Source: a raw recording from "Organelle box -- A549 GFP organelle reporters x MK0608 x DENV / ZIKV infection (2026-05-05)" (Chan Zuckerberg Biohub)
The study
Live A549 human lung adenocarcinoma cells carrying a GFP organelle marker and an mCherry virus reporter are filmed every 6 h on a spinning-disk confocal, with or without dengue or Zika virus, and with the antiviral MK-0608 (blocks viral genome replication) or its solvent DMSO.

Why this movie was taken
It is one field of the uninfected, DMSO-treated well G2 (16 fields, which may overlap), a control for the MK-0608 well (G3) and the Zika well (G4). Top left: GFP-tagged G3BP1, a stress granule marker, as a maximum projection that may not span the cells' whole depth. Top right: label-free phase, one plane. Bottom left: mCherry reporter pAL17, a ZIKV translocation sensor; from general knowledge, such sensors are anchored in the endoplasmic reticulum and move into the nucleus once cut by the viral protease. Bottom right: merge, GFP green, mCherry magenta. Only 4 frames, at 0, 6, 12 and 18 h after the first; cells can move, divide or detach unseen between them. 0.353 µm per pixel. Fluorescence is shown at gamma 0.7 with fixed contrast; the brightest parts can saturate. Bleaching, drift and focus are uncorrected. The field was not chosen for what it shows.

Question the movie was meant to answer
Without virus or antiviral, how are G3BP1 and the sensor distributed, and do they or the cells change over 18 h?

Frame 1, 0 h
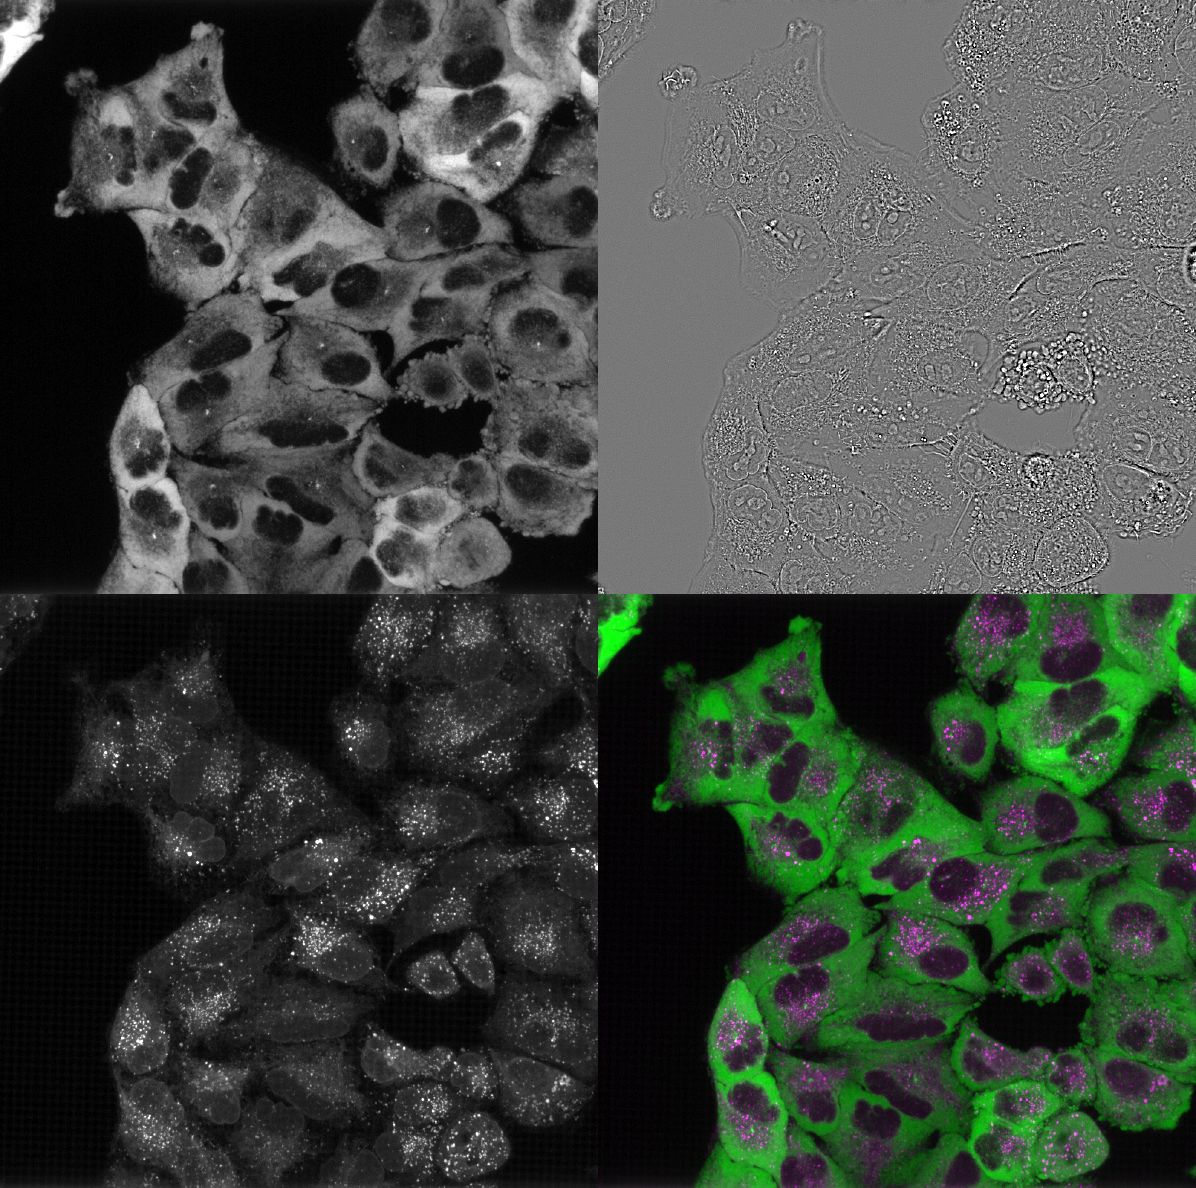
These A549 cells, an epithelial line from lung adenocarcinoma, form a spread sheet with free edges, and the experiment asks how two reporters behave without virus or drug. G3BP1 is an RNA-binding protein that normally stays dissolved in the cytoplasm. When stress stalls translation and releases mRNA from ribosomes, it condenses with that RNA into stress granules. The sensor should stay tethered to the ER until a viral protease cuts it and frees mCherry to enter the nucleus.

The cells now look largely unstressed by this measure: G3BP1 fills the cytoplasm smoothly and is excluded from the nuclei, several of them lobed. Many cells carry one or two tiny G3BP1 spots near the nucleus, too few for a typical stress granule response; their identity is unknown. Cytoplasmic levels differ between neighbours, probably reflecting unequal expression.

The sensor gives a weak cytoplasmic haze with faint nuclear outlines, as an ER anchor would predict, plus many bright puncta clustered beside nuclei. These are probably lysosomes, where mCherry resists degradation, though aggregates are possible. Nuclei are about as dim as the surrounding haze, the baseline against which cleavage must be judged.

The culture is dividing. Below the central gap one rounded cell has no nuclear outline, and a bar across its middle excludes G3BP1 and sensor puncta, as a metaphase plate would; its G3BP1 stays diffuse. Two small, blebbed cells with intact nuclei border the gap, perhaps respreading daughters, perhaps stressed or dying.

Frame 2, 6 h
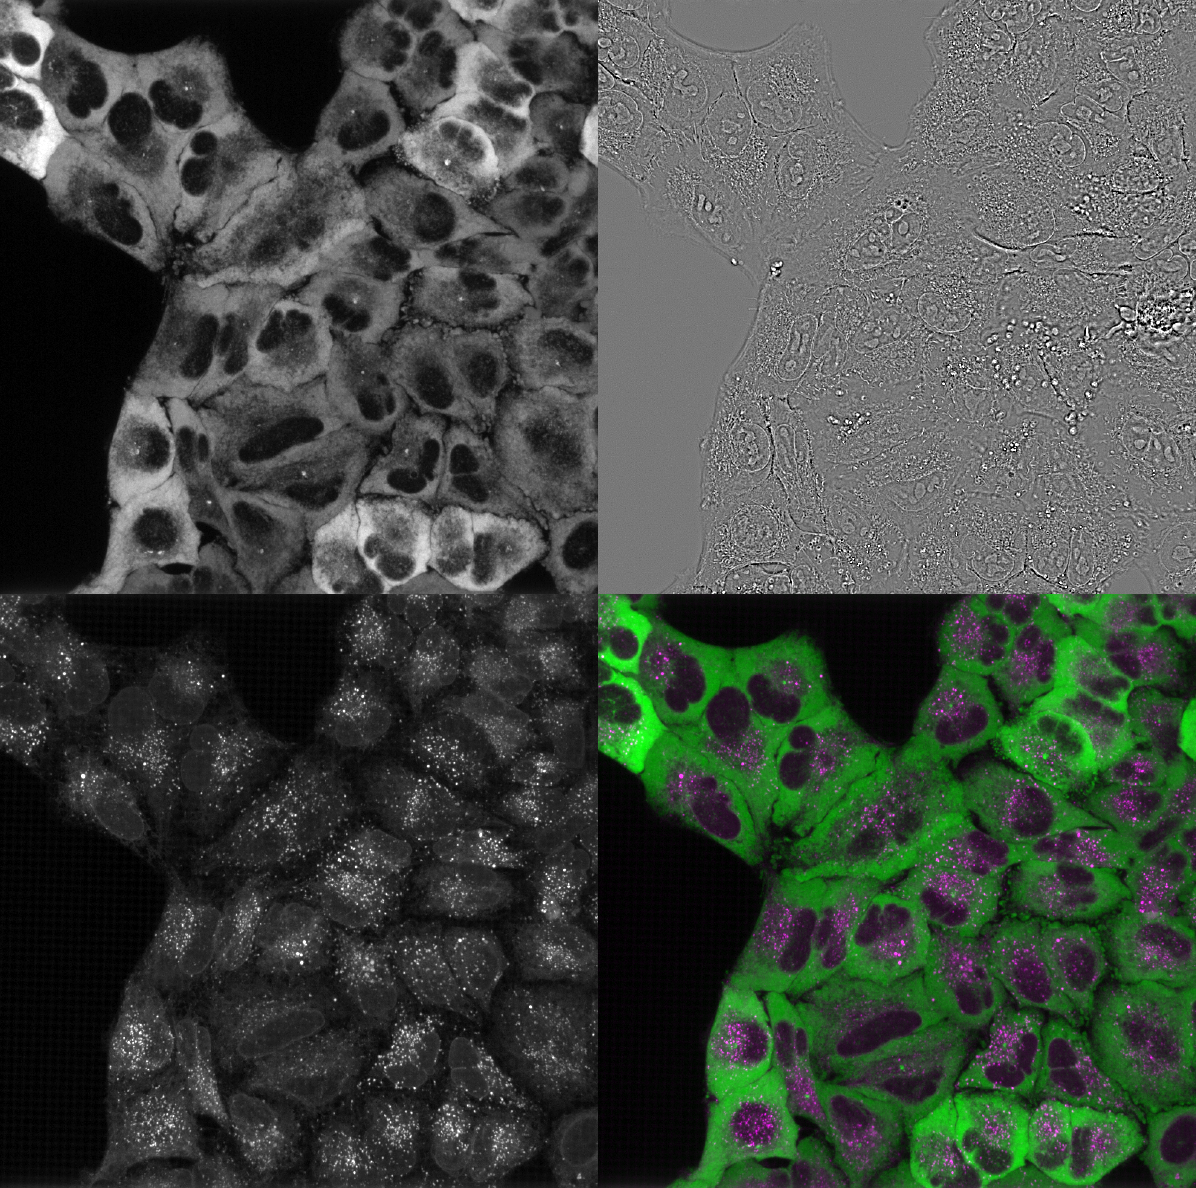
The sheet has closed up over these six hours, its cover of the field rising from about 66 to 75%. Cells now cover the central gap, the upper-left group has joined brighter cells beside it, and the once separate upper cell touches its neighbours. Spreading, crawling and division would do this; the free edge now bows inward between anchored points, as expected of an edge under tension. The metaphase cell is gone. Two brighter cells sharing a straight border lie about where it was, possibly its daughters, but their descent was not seen.

Where the two small blebbed cells lay, two larger, flat cells now sit side by side with similar G3BP1 levels. That favours respreading cells, perhaps daughters after mitosis, over dying ones, although identity across six hours is inferred. Refractile beads still line this pair and partly coincide with small G3BP1-containing bumps at their edges, so they are probably surface blebs or vesicles. The larger rough clump farther right, largely without matching G3BP1, is probably debris.

G3BP1 stays diffuse apart from the sparse spots, so neither migration nor crowding has triggered evident stress granules. The sensor also remains mostly in perinuclear puncta. In one lower-left cell they overlap the nucleus, but as discrete dots, probably above or below it, rather than the diffuse nuclear filling expected after cleavage.

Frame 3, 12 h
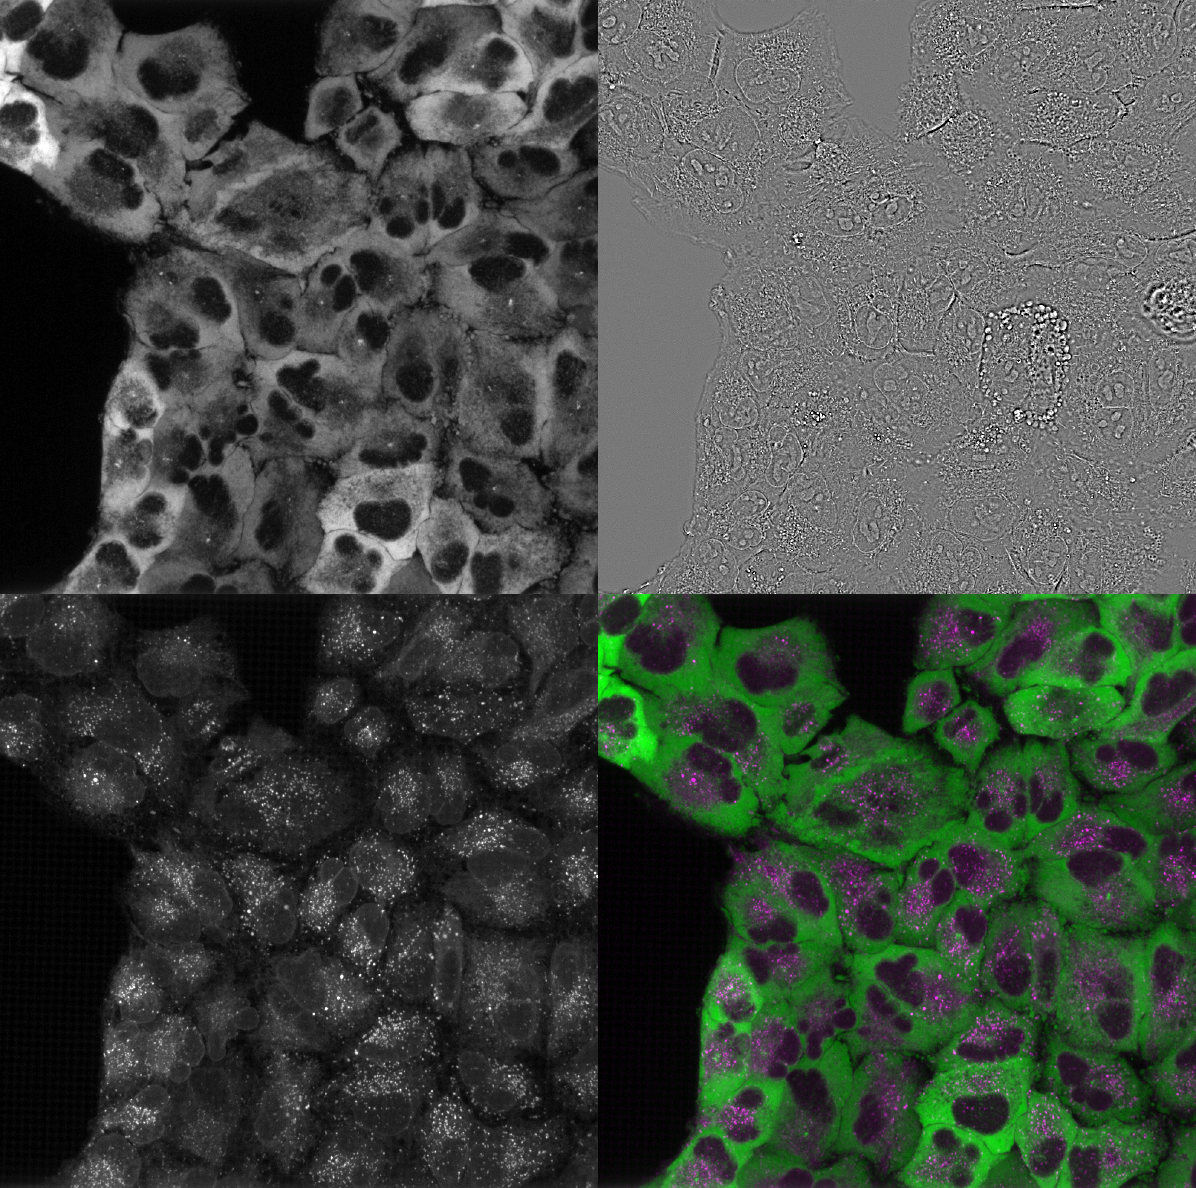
The epithelial sheet is still growing and crawling into free space. Its left edge has pushed outward, by about 10 µm in the notch, the small lower gaps between cells have filled, and neighbours have rearranged. Division probably contributes: where a single cell stood beside the upper opening, two small cells of matching G3BP1 level now touch. On the lower-left edge, four smaller, moderately bright cells occupy the stretch where two very bright ones lay. Both could be daughters, though neither mitosis was seen and migration could also place them there.

A likely abnormal division shows below the upper opening. One cell there had a single round nucleus at 0 and 6 h; two tightly paired cells, each with several G3BP1-free compartments, now lie in its place. Such lobed or multiple nuclei can follow a mitotic error. Others, striking near the lower-left edge, resemble those present from the start, so they are not a clear response to culture.

G3BP1 remains diffuse with only sparse spots, and the sensor remains in perinuclear puncta without evident nuclear filling. The refractile beads now form a ring around two living cells, probably the once-blebbed pair. One of these has narrowed and its sensor haze is stronger, as if it had contracted and thickened. The clump at far right lacks matching G3BP1, consistent with a dead-cell remnant.

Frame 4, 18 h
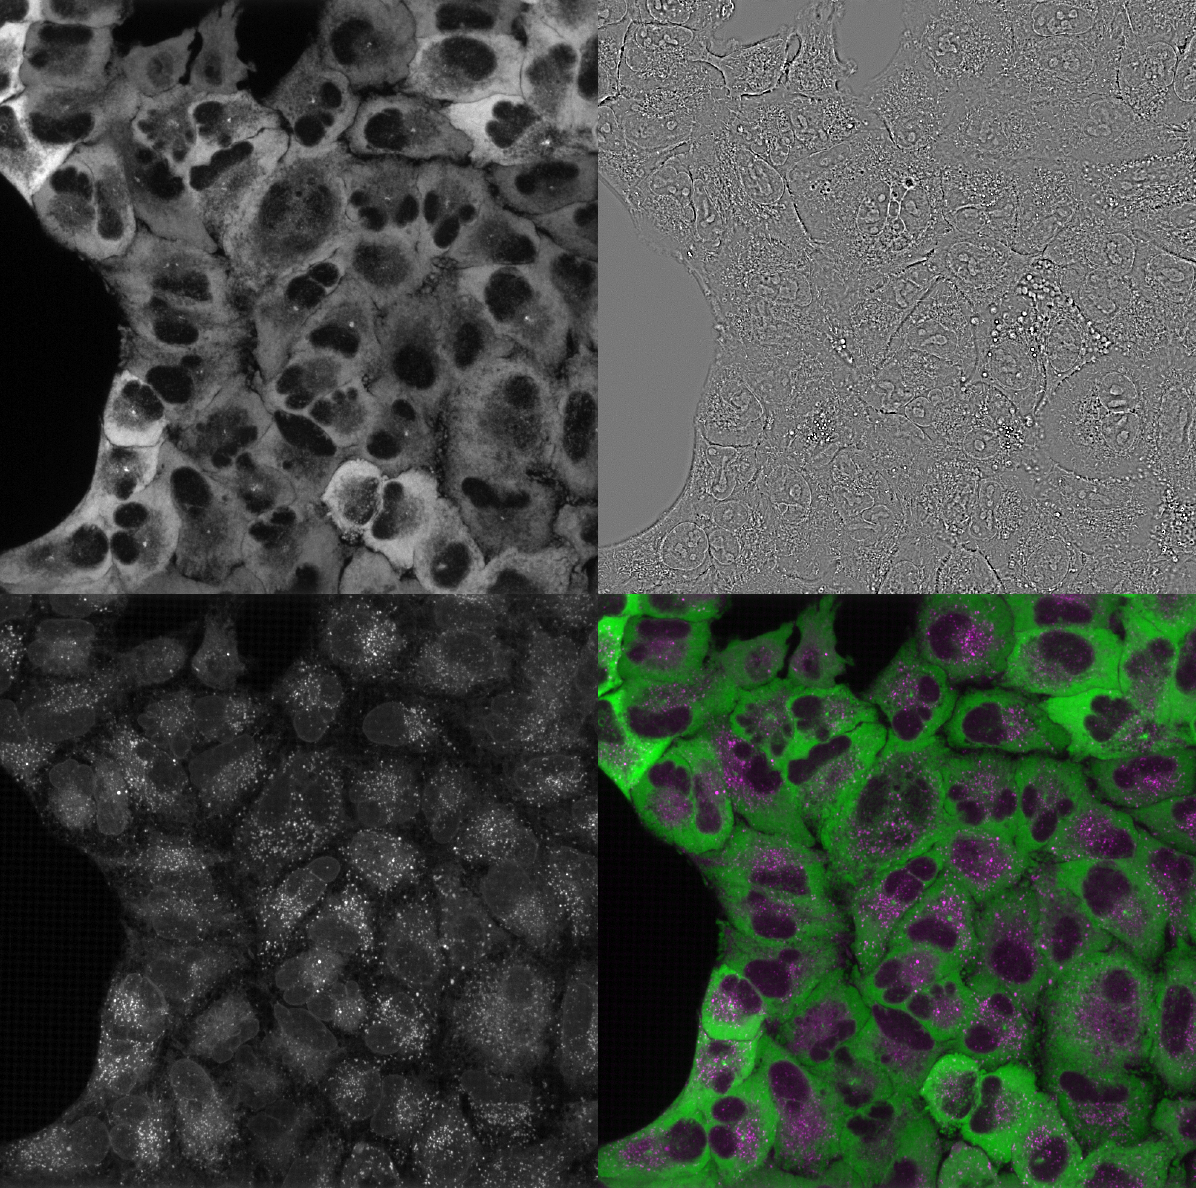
The epithelial sheet keeps advancing, and its open left margin is now a smooth, inward-bowing arc. The arc arises because cells above and below crawl or spread outward by roughly 10 to 25 µm while the middle of the edge hardly moves. A contractile actin cable often shapes such edges in other epithelia, but actin is unlabelled here. Cells have also narrowed the upper gap, with two small, ragged-edged cells at its border, probably still spreading.

Two cells with lobed or multiple nuclei, tightly paired at 12 h, have moved their nuclei apart and show a clearer boundary, consistent with daughters spreading after an imperfect mitosis. The cell that had narrowed inside the refractile ring is broad again, and both cells of that pair are flat with intact nuclei. Beads still line parts of their borders, now without clear G3BP1 counterparts, so the cells probably survived a reversible contraction.

G3BP1 stays diffuse with sparse spots, and the sensor stays punctate with only dim nuclear haze. The puncta are dimmer than at 0 h, by about a fifth at the median, while the haze between them is unchanged; bleaching of a long-lived pool, dilution by growth or turnover could each explain this. Across the four time points, growth and rearrangement alone produced neither evident stress granules nor sustained nuclear translocation, though brief responses could be missed.

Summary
A549 cells spread, crawl and divide to fill free space, while G3BP1 and the sensor wait for signals this control should not supply: translational arrest and viral protease. At 0 h the sheet has a ragged edge, one cell in apparent metaphase, and a central gap bordered by two small, blebbed cells. By 6 h cells cover the gap, and two flatter cells of similar G3BP1 level lie there, probably the same pair respread. At 12 h small, matched neighbours suggest further division, and two cells with several nuclear compartments replace one with a single round nucleus. By 18 h cells above and below the left notch have advanced past its nearly still centre, leaving a smooth, inward-bowing margin, as an edge under tension would. Cells cover about 66% of the field at first and 82% at the end.

Throughout, G3BP1 stays dissolved in cytoplasm and largely excluded from nuclei, apart from sparse spots. The sensor stays in perinuclear puncta, probably lysosomes or aggregates, over a weak haze with faint nuclear outlines that fits ER anchoring. Refractile beads persist around the once-blebbed pair, which stays alive; a separate refractile clump is probably a dead-cell remnant.

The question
For this field the answer is that the cells change and the reporters mostly do not. Distinct G3BP1 spots number 34 to 45 in every frame, and nuclear sensor haze stays about equal to that of the surrounding cytoplasm (median ratio 0.9 to 1.1). Two other fields of this uninfected well behave alike. In two Zika fields the same measures respond: spots rise from 32 and 45 to about 480 and 520 by 18 h, and the nuclear ratio reaches about 2.7 by 12 h. Low baseline here is therefore not blindness of the reporters. One slow change is that sensor puncta dim by about a fifth while the haze holds; bleaching, dilution and turnover are not separable.

Six-hour sampling cannot exclude brief granules or transient nuclear entry around mitosis. Puncta overlapping nuclei in projection also complicate nuclear measurements. Fields of one well are not independent replicates, and this field alone cannot say what MK-0608 does.

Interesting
First, many cells have lobed or multiple G3BP1-free nuclear compartments, already at 0 h and striking at 12 and 18 h. One pair apparently arose from a cell with a single round nucleus between 6 and 12 h, which makes mitotic error more likely, though the division was not seen. Labelled histone filmed every few minutes, DNA-content measurements and the parental line would separate inherited shape from new errors.

Second, many cells carry one or two small G3BP1 spots beside the nucleus in every frame. Their number and place suggest centrosomes, with low confidence. They coincide with sensor puncta little more than chance predicts, which argues weakly against autofluorescent bodies; small condensates remain possible. Staining pericentrin and endogenous G3BP1, with cycloheximide to dissolve stress granules, would test these.

Third, most bright sensor signal is punctate rather than reticular. Lysosomal turnover of the ER sensor is moderately likely, since mCherry resists lysosomal proteases and can accumulate after losing its fusion partner (PMC10085801). It could leave less intact sensor for a virus to cut, although enough remains for clear nuclear filling in the Zika fields. LAMP1 and ER co-labelling, bafilomycin treatment and blots for mCherry fragments would distinguish turnover from aggregation.

